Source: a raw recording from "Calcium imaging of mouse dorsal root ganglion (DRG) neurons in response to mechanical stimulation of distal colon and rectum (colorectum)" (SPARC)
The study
The authors keep the mouse colorectum, spinal nerves and T12 to S1 DRGs connected in warm Krebs solution, stimulate the colorectum mechanically and then chemically, and record which DRG neurons respond and where they lie.

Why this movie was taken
It is one of many recordings, each covering one ganglion, made to characterise colorectal afferents. This is the L1 DRG of a 23-week male, zymosan group (treatment not explained in the record). The stimulus, inferred from the file name, is probably graded distension (15 to 60 mmHg); onset times are not recorded. VGLUT2 neurons express GCaMP6f (brighter when calcium rises); only a small share of a ganglion's neurons serve the colon. Top: widefield fluorescence, reduced in size. Bottom: the same field, aligned, showing each spot's rise over baseline relative to its surroundings (black none, white 30%), lightly smoothed; it hides field-wide changes, and movement, focus shifts or debris can light it up. Rings or crescents during shifts are probably dust. One frame in 11 of 1926 was kept, so brief events may be missed. There are no time stamps (complete recordings in the series last about 30 to 35 s) and no reliable scale.

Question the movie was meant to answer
Do any neurons in this ganglion change their calcium signal during the stimulus, and if so which, when and for how long?

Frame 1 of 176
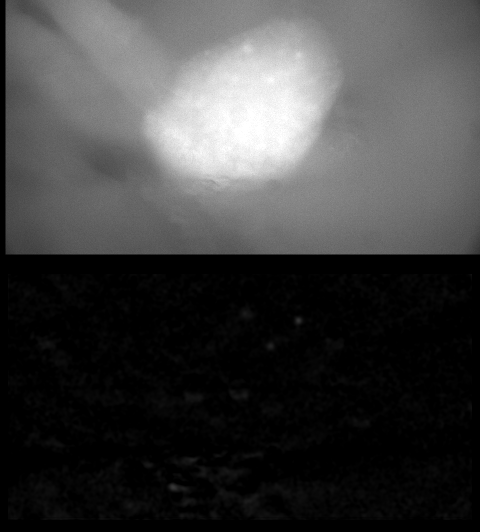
The dorsal root ganglion holds the cell bodies of sensory neurons whose peripheral axons reach, among other targets, the colorectum, while their central branches run to the spinal cord. Stretching the gut wall is known to open mechanosensitive channels in colonic endings. Spikes then travel along the nerve to the soma, where they open voltage-gated calcium channels, and GCaMP6f brightens as it binds the entering calcium. Distension, if that is the stimulus, therefore tests which few VGLUT2 neurons in L1 carry colonic input. Zymosan often sensitises such afferents in other work, but one ganglion cannot show that.

The ganglion is now mostly quiet: its packed somata merge into one bright oval of resting GCaMP6f signal and out-of-focus light, joined by paler strands, probably nerve or root. Three compact, soma-sized spots near its far margin, opposite the wrinkled edge, stand out from their neighbours, and each matches a faint spot in the rise map. These neurons may already hold slightly raised calcium, perhaps from spontaneous firing or an earlier stimulus, but a small focus difference could produce the same weak signal. The streaks along the wrinkled edge lie mostly outside the neuronal mass, so they more likely reflect shifting capsule or connective tissue than firing. No response can be tied to the stimulus yet.

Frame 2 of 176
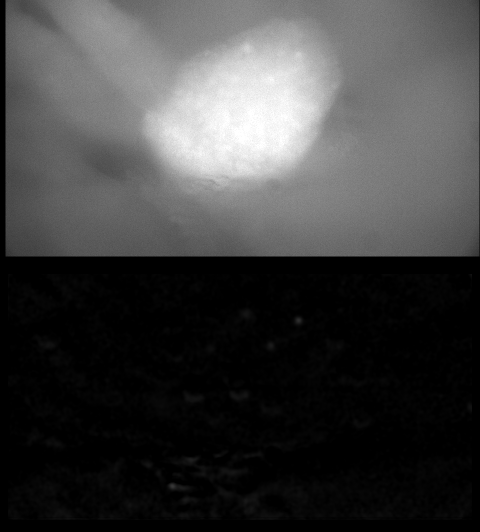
The ganglion stays near rest over this short step, probably about 0.2 s if this recording has the usual length, and no neuron shows a new calcium rise. The same three soma-sized spots near the far margin remain above their neighbours, but all dim slightly: the deeper one loses about a fifth of its signal, the other two less. That persistence makes random pixel noise less likely, and the unequal losses lean toward calcium already being cleared after earlier firing. A small focus change could still contribute over so short a step. In DRG somata GCaMP6f usually takes 1 to 2 s to return to baseline (PMC6513768), so only a small part of such a decay would fit here.

Two small crescents deeper in the ganglion are a little clearer, but their matching shape, together with a slight shift of the field, points to dust rather than active somata. The streaks beyond the wrinkled edge also persist, consistent with moving connective tissue. Nothing yet indicates that colonic input has reached these cell bodies.

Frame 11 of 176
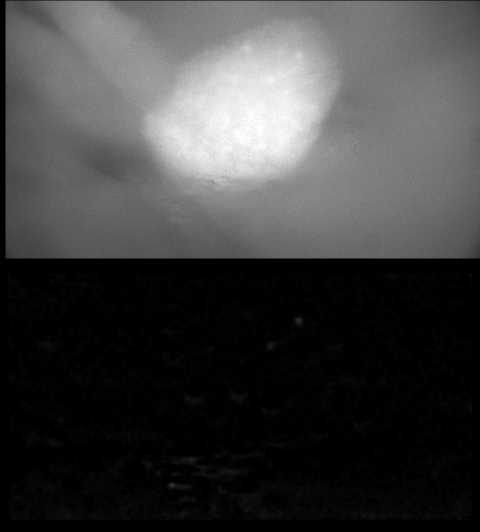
Three neurons near the ganglion's far margin, which began with weak signals, now behave differently. The soma nearest the nerve or root strand fades steadily in the rise map and is almost lost from it by now, roughly 1.5 to 2 s later if the recording has the usual length. It still shows as a bright cell body in the raw image, so it has nearly returned to its own baseline. This fits calcium being pumped out and GCaMP6f releasing it after earlier firing.

The neuron farther along the same margin holds its rise almost unchanged, so it probably keeps firing. The deeper one dims to about 1% above baseline, then climbs back past 3% within about half a second, in the raw image as well as the rise map. That is too large and too steady for noise, so a fresh burst of spikes is the likeliest cause. A single focus change shared by all three now explains the signals less well. The field begins a small shift only in the last two frames, after the deeper cell has started to brighten, so movement did not start that rise. No new neuron joins in, and nothing suggests a distension response yet.

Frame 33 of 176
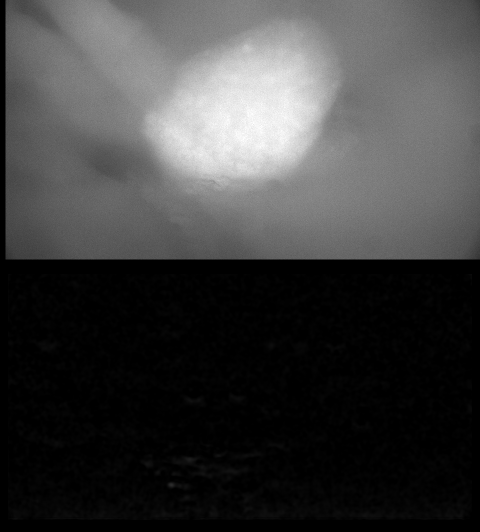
Two neurons near the far margin, the only cells clearly changing, now end one calcium rise, give a second, smaller one, and fall back toward baseline. The deeper soma reaches its peak first, in the raw image as well as the rise map, while its neighbour on the margin is still raised. Both fade over about a second and a half if the recording has the usual length, partly recover together, and are nearly lost by now. Short bursts of spikes are the likeliest cause: calcium enters through voltage-gated channels, then is cleared as GCaMP6f lets go of it.

The soma nearest the nerve or root strand stays bright in the raw image but does not join in, which argues against focus shifting evenly across the ganglion. The tissue also stays displaced by an almost constant amount, about half a soma width, throughout these two rises, so local movement explains them poorly. If a pull on the attached gut holds it there, neither cell simply follows it, because both rise and fall while the pull is steady. Whether they fire spontaneously or carry colonic input stays open, and no other neurons are recruited.

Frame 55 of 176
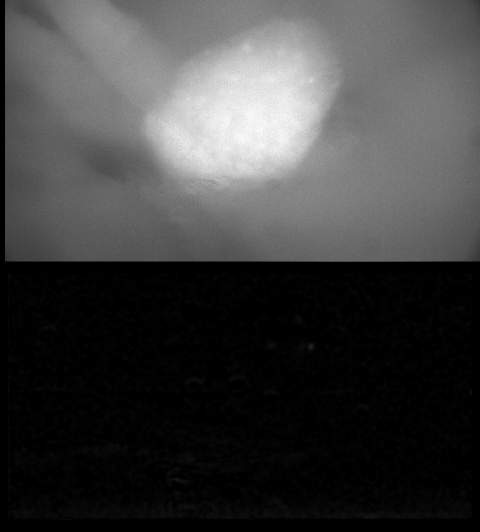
Three neurons in the far half of the ganglion give overlapping but staggered calcium rises. The deeper soma, the one that flared before, climbs for roughly 1.5 s if the recording has the usual length, stands out in the raw image at its peak, and has fallen to about a third of it by now. The soma nearer the margin brightens while the first is declining, then loses more than half its signal within about a second. A third, new cell near the side of the ganglion away from the nerve strand has just switched on and is sharp in the raw image. The first cell's climb suggests a spike train adding calcium faster than the soma clears it.

The ganglion itself slides back early in this period, after staying displaced for about 5 s, and about 1.7 s later is displaced again, roughly twice as far. In this kind of preparation the colorectum is distended in 5 s pressure steps (PMC6513768), so the pull of a filling gut through the nerves is a likely cause, though no pressure is recorded here. On that reading the deeper soma fires most in the pause between steps and the new cell starts about 1.3 s into the second step. That order fits the stretch poorly, so spontaneous firing is at least as likely. Most of the ganglion shows no local response.

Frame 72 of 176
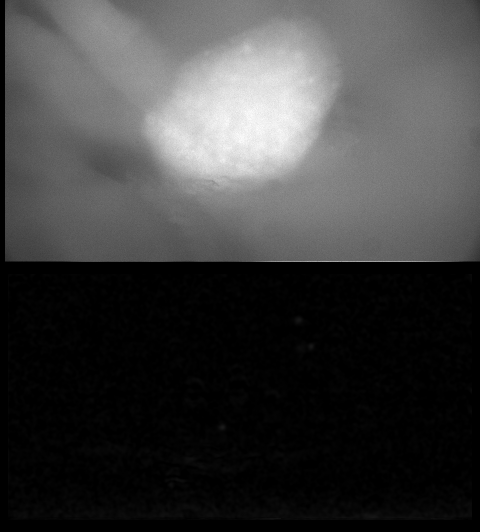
The neuron near the side of the ganglion away from the nerve strand completes most of a calcium transient, while activity passes to other cells. Its GCaMP6f signal climbs for about 1.5 s, if the recording has the usual length, and the soma is sharp in the raw image at its peak. It then declines over a similar time to just under a third of that peak, so calcium entry probably outpaced clearance during a spike train and then slowed or stopped. The deeper soma's last trace is lost early on.

As this cell fades, the soma nearer the far margin brightens again, at the site that flared before. A new soma-sized spot also appears toward the wrinkled edge, faint at first and then clearer, with a matching raw spot, so activity is no longer confined to the far half. The ganglion stays at its second, larger displacement until the very last frame, so neither the fall of the first cell nor the two late rises can come from movement. If the displacement reflects a held distension step, these neurons switch on and off while the stretch is constant. Such turn-taking suits independent firing better than one synchronous stimulus response.

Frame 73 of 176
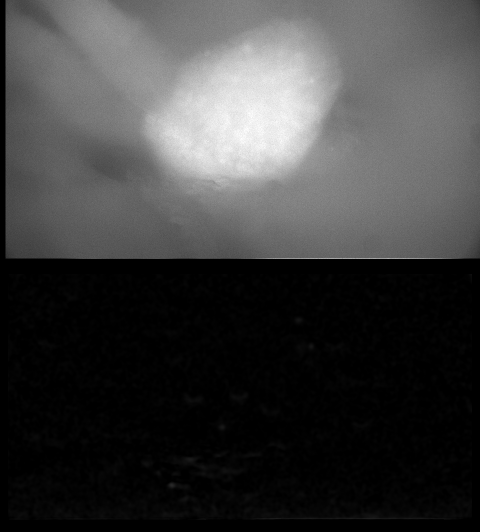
The same three neurons keep their small calcium rises over this short step, probably about 0.2 s, and no new cell joins them. The soma near the far margin, the remnant in the cell near the side away from the nerve strand, and the soma toward the wrinkled edge all stay in place in the rise map, though each looks slightly dimmer. Calcium clearance could produce that, but the tissue shifts here, and a loss this small and shared may be only blur or focus.

The shift itself is a useful test. Dust crescents inside the ganglion flip their shape and streaks brighten along the wrinkled edge, while the three spots remain compact and stay with the tissue, as cell bodies should. The brightest new speck lies beyond the wrinkled edge, outside the neuronal mass, so it is probably moving connective tissue rather than a firing soma. The ganglion is sliding back after a second displacement of about 5 s, as long as the first. Two equal holds would fit timed distension steps better than random drift.

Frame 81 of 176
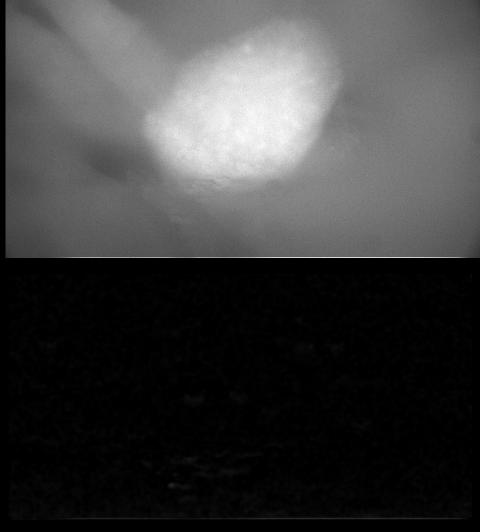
The three active neurons clear their calcium at different times, and by now the ganglion is close to rest. The soma near the far margin loses most of its signal first, within about half a second if the recording has the usual length. The cell near the side away from the nerve strand strengthens again for about half a second, and the soma toward the wrinkled edge flickers up with it. The wrinkled-edge cell then fades, and the side cell dims last, to a trace. The staggered order fits separate firing histories: as each cell's spikes slow or stop, pumps and exchangers remove calcium and GCaMP6f dims.

Dust crescents and streaks are also strong at the moment of the side cell's gain, but the tissue hardly moves then and the raw soma brightens too, so a few more spikes are the better explanation. The wrinkled-edge flicker is small and less secure. A very faint spot returns near the far margin, too weak to call renewed firing. No new neuron is clearly recruited. With the ganglion back near its resting position, the side cell's gain comes while the gut is probably not being stretched.

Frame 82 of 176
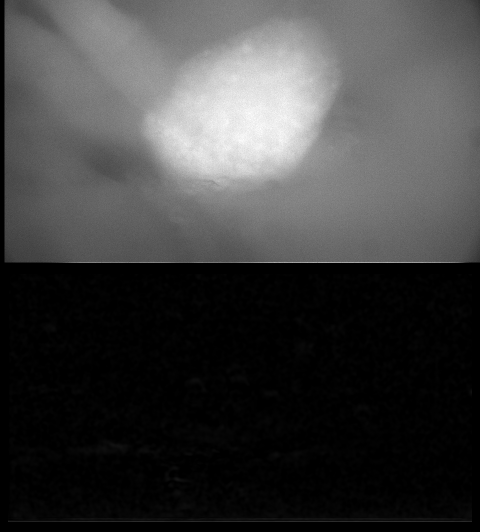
The ganglion's neurons stay near rest over this short step, and none starts a clear calcium rise. The very faint spot near the far margin is no longer distinct, too weak to separate a fading remnant from fluctuation. The last trace in the cell near the side away from the nerve strand fades further, to the edge of detection. Continued calcium clearance could explain that, but the tissue jumps within the same interval, so such small signals could also be lost to blur or focus.

The marks that change most behave like movement artefacts: crescents inside the ganglion flip into arches together, as in the earlier shifts, and the streaks along the wrinkled edge rearrange. Spikes in separate neurons would not reshape all of these at once. This is the third such jump in the same direction. The two before were each held for about 5 s, with under 2 s between, much like the timed 5 s pressure steps used in this kind of preparation (PMC6513768). The jump therefore probably marks the start of a third distension step pulling on the attached nerves, although no pressure trace confirms it. No neuron answers it at once.

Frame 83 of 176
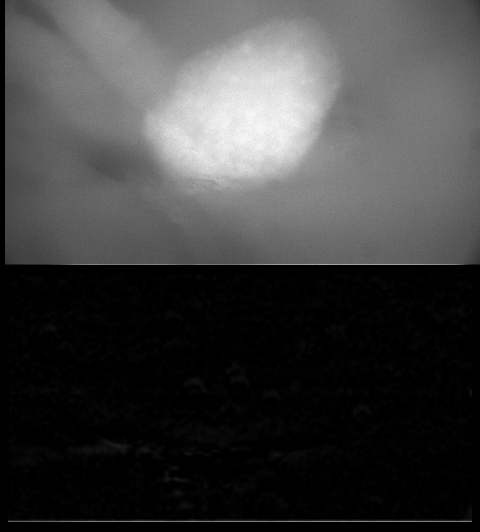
The ganglion's neurons remain near rest while the tissue keeps moving, and no soma shows a convincing new calcium rise over this step of probably about 0.2 s. The arches inside the ganglion strengthen together and keep the orientation they took after the last jump, while the streaks along and beyond the wrinkled edge brighten. This fits one displacement that is still growing, with dust fixed in the light path sliding relative to the ganglion, better than spikes in several cells at once.

A faint, irregular patch at the ganglion's border, on the side away from the nerve strand, is slightly clearer. It lacks a distinct soma in the raw image and lies where a crescent sat earlier, so dust is likelier than firing. A second faint spot begins to show just inside that side of the ganglion, about halfway between the far margin and the wrinkled edge. It is still too weak to call a neuron. The displacement is already larger than the earlier two, as a higher pressure step pulling through the nerves would produce, yet no prompt colonic response is visible.

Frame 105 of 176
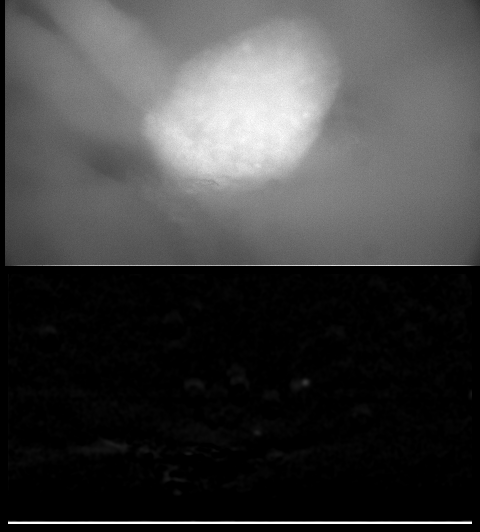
A neuron on the side away from the nerve strand, not active before, starts a calcium rise and holds it. It lies about six soma widths toward the wrinkled edge from the side cell that flared earlier, so it is a different cell. Its soma emerges within about 0.7 s, if the recording has the usual length, climbs for up to another second, then stays near its peak for over 2 s and is sharp in the raw image. Continued spiking probably keeps calcium entry balanced against clearance. The arches nearby barely change meanwhile, so movement explains this rise poorly.

A dimmer, broader spot beside it, toward the nerve strand, starts slightly earlier and climbs more slowly. Scattered light from the bright cell could not precede it, so a deeper neighbouring neuron is more likely. At the end another new soma lights up toward the wrinkled edge, away from the one active there earlier.

The bright cell begins about half a second after the ganglion was displaced for the third time. If that displacement reflects a distension step, a higher-threshold colonic afferent could respond so, but one coincidence is weak evidence and ongoing spontaneous firing remains possible.

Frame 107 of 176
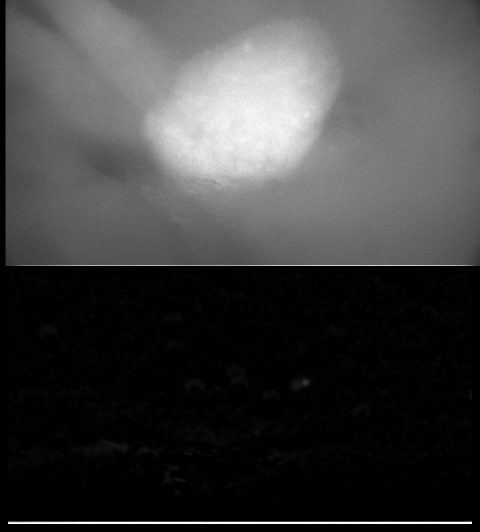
The bright neuron on the side away from the nerve strand keeps its calcium raised, while the new soma toward the wrinkled edge loses about half of its brief rise. Over probably about 0.4 s, the second cell dims in both the rise map and the raw image. The tissue has not yet moved, so blur explains this poorly; a short burst followed by calcium clearance is the likeliest cause.

The side neuron stays compact and bright in both views, as continued spiking would keep it, although slow calcium clearance could also bridge so short a step. The broader spot beside it persists too and even strengthens slightly while the arches weaken in the map, so it is unlikely to be dust and is probably a deeper neighbour. No further neuron joins in, so the sustained activity is confined to this adjacent pair.

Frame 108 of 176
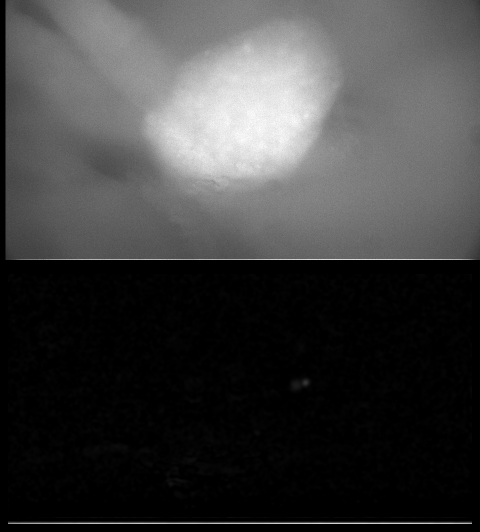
The bright neuron on the side away from the nerve strand keeps its calcium raised while the tissue jumps again, probably over about 0.2 s. Its soma is a little softer in the raw image but stays compact in the rise map. The broader spot beside it also persists and now stands out as separate and dimmer. The arches inside the ganglion vanish and the edge streaks fade, as expected if the tissue has slid back toward its baseline position relative to fixed dust. This pair is therefore very unlikely to be a movement artefact, and two adjacent active cells, the second probably deeper, explain it better than scattered light.

The soma toward the wrinkled edge has now fallen to a trace, completing a decline that began before the shift, which favours calcium clearance over blur. A very faint spot toward the far margin is too weak to call firing.

The third displacement has lasted about 5 s, like the two before, so a distension step has probably just ended. The pair does not dim at once, but GCaMP6f needs a second or two to show that spikes have stopped.

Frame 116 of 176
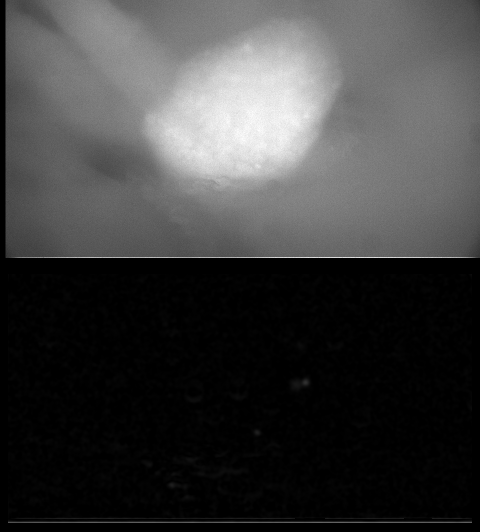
The soma toward the wrinkled edge starts another calcium rise, while the bright neuron on the side away from the nerve strand holds its own. From a bare trace, the first cell's GCaMP6f signal climbs over about half a second, if the recording has the usual length, then stays up with a matching raw spot. This is its second active period, so it probably fires in repeated bursts, letting calcium clear between them.

Movement explains the rise poorly: crescents return before the soma brightens, then weaken at the end while it persists. That also makes its earlier rise more credible.

The side neuron has now held near its peak for roughly 4.5 s, and the broader spot beside it persists too. The ganglion has been back near its resting position for about 1.6 s, within which other cells in this ganglion have lost most of their signal. Continued spiking is therefore favoured over slow clearance. If the displacement followed a pressure step, the side neuron keeps firing in the pause and the wrinkled-edge cell begins there. That makes a direct report of stretch less likely for either, though an after-discharge in the side cell is possible.

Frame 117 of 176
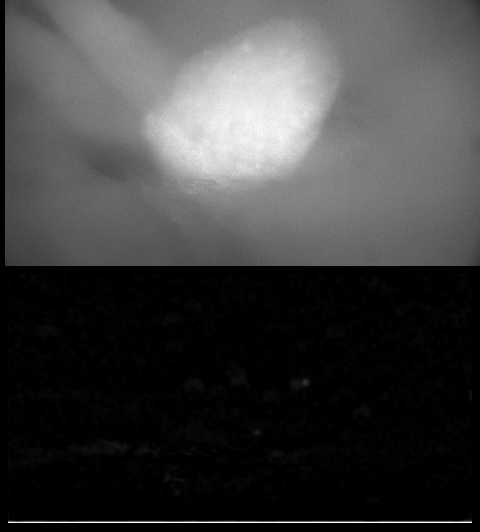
The bright neuron on the side away from the nerve strand and the soma toward the wrinkled edge both keep their calcium raised while the ganglion jumps, probably over about 0.2 s. Each stays compact and in place relative to the tissue. The wrinkled-edge soma looks somewhat dimmer in the raw image, which has softened, so blur could account for that as well as early calcium clearance.

No new neuron has joined them. Several broad arches appear together, one outside the neuronal mass where no somata are expected, and the streaks along the wrinkled edge lengthen. Dust fixed in the light path and sliding connective tissue explain these better than recruitment. The broader spot beside the side neuron loses only about a tenth of its signal and keeps its place while the arches change abruptly, so a deeper active cell remains its best explanation.

This is the fourth jump in the same direction and the largest, about two soma widths, after another pause of under 2 s. A last and strongest distension step pulling on the nerves would produce it, though no pressure is recorded. Neither active cell brightens in answer.

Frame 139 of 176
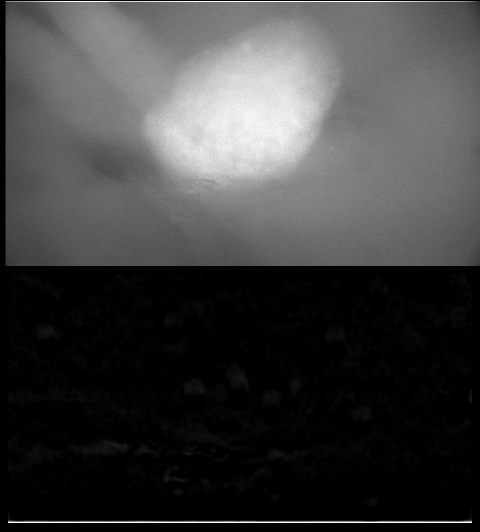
Two of the three active neurons now stop firing, or slow markedly, and clear their calcium. The bright neuron on the side away from the nerve strand starts dimming about 1 s after the last jump, fades over about 2 s if the recording has the usual length, with one brief hesitation, and is then lost from the rise map, ending more than 8 s of raised calcium. The soma toward the wrinkled edge strengthens while the first declines, then fades to a small remnant. Pumps and exchangers probably lower calcium once spikes no longer replenish it.

The broader spot beside the bright neuron outlasts it at nearly constant strength, in the raw image too, which rules out scattered light from that cell. Its outline becomes elongated, so nearby dust may distort it, but a deeper neuron that stays active is the better reading. In the far half, the deeper soma that flared early gives one small, brief rise.

The arches hold steady throughout, so the tissue stays at its largest displacement and movement does not explain the losses. If a strong distension step is being held, the bright neuron falls silent during it. That is unlike an afferent encoding pressure, unless it has adapted, and spontaneous firing fits at least as well.

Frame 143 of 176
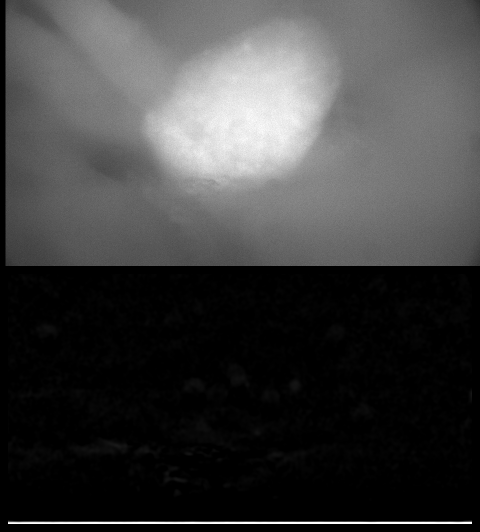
The deeper neighbour of the silent bright neuron, on the side away from the nerve strand, brightens again. Its spot had stayed dim and elongated, and over the last 0.2 to 0.4 s or so, if the recording has the usual length, it becomes a compact, round, soma-sized spot. The bright neuron itself, about one soma width farther toward the border, remains at baseline. Renewed or faster spiking in the deeper cell could be adding calcium.

The arches and edge streaks weaken in the final step, as the tissue begins to slide back. The deeper cell gains while these fade, which favours firing over dust, although part of the change in outline may come from dust moving off it.

A tiny spot also appears toward the wrinkled edge, at the site of the cell that bursts intermittently, probably the start of another rise. The fourth displacement, like the others, has lasted about 5 s, so this probably coincides with the end of a distension step rather than its onset.

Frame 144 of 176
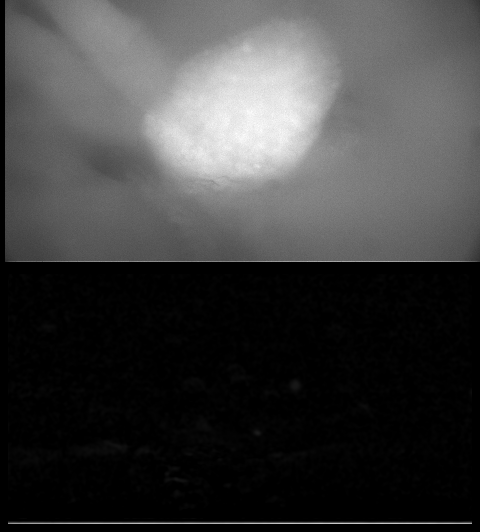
The deeper neuron on the side away from the nerve strand keeps brightening slightly, while the soma toward the wrinkled edge clearly starts another calcium rise. Over this step of probably about 0.2 s, the tiny spot there strengthens, and a matching bright point more than doubles its contrast in the raw image, at the site of the cell that has fired in bursts. Spikes are probably restarting calcium entry there. The ganglion jumps and looks sharper in the same step, so better focus could account for part of this gain.

The arches fade almost to nothing as the tissue slides back, yet the deeper cell becomes a compact, isolated spot. Dust moving with the arches cannot explain it, which settles that this is a cell separate from the bright neuron beside it. That bright neuron does not return. The wrinkled-edge burst begins as the pull is released, so it is not a response to increasing stretch. A shared input to these two cells is not needed, because the deeper one had stayed active throughout.

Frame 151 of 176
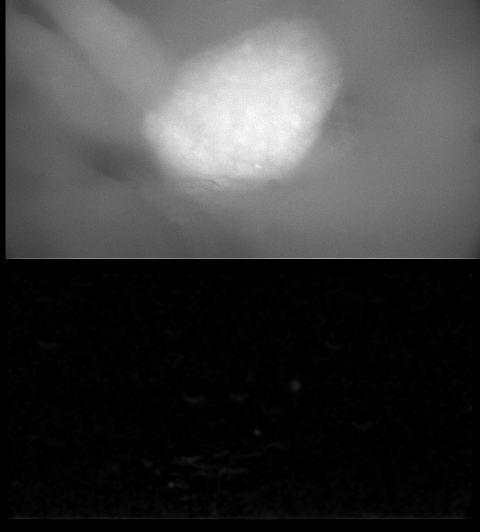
The deeper side neuron and the soma toward the wrinkled edge both hold their calcium rises for about 1.3 s, if the recording has the usual length. The deeper cell is steady at the highest level it reaches, slightly above its earlier one beside the bright neuron, while the wrinkled-edge cell flickers. Repeated spiking probably lets calcium enter about as fast as it is cleared, since a single brief burst should have started to fade. The bright neuron next to the deeper one stays silent.

The tissue drifts meanwhile: crescents inside the ganglion gradually return in the opposite orientation, and streaks build along the wrinkled edge. Both somata stay compact and in place throughout, and the wrinkled-edge cell is a distinct bright point in the raw image by the end. Better focus alone is therefore an unlikely cause of its gain.

No new neuron joins in. The ganglion is settling back toward rest, so if the displacements were distension steps, both cells fire after the stretch has been released. That suits ongoing spontaneous firing, or an after-discharge, better than a direct response to pressure.

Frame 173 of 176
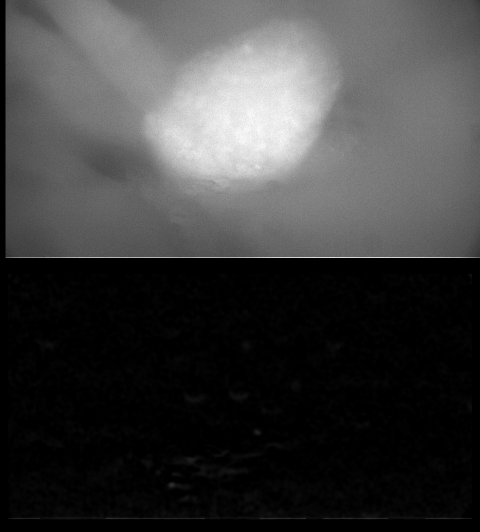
The soma toward the wrinkled edge falls silent and fires again, while the deeper side neuron winds down. The first cell clears its calcium within about 1.3 s, if the recording has the usual length, stays near baseline for roughly another second, then brightens again with a matching raw point. This fits the intermittent bursting suggested earlier. The deeper side neuron instead fades gradually over nearly 4 s to less than half its peak. Because that is slower than other cells here clear calcium, its spikes probably thin out rather than stop abruptly.

Crescents inside the ganglion stay nearly steady while the wrinkled-edge cell returns, so movement explains that recovery poorly. The tissue also makes no new jump, so this burst needs no new stretch of the gut. The divergence of the two cells further favours independent firing.

A faint, compact spot also emerges late in the far half and keeps strengthening. It lies about four soma widths toward the nerve strand from the deeper far-half soma active earlier, so it is another cell, probably beginning a weak calcium rise.

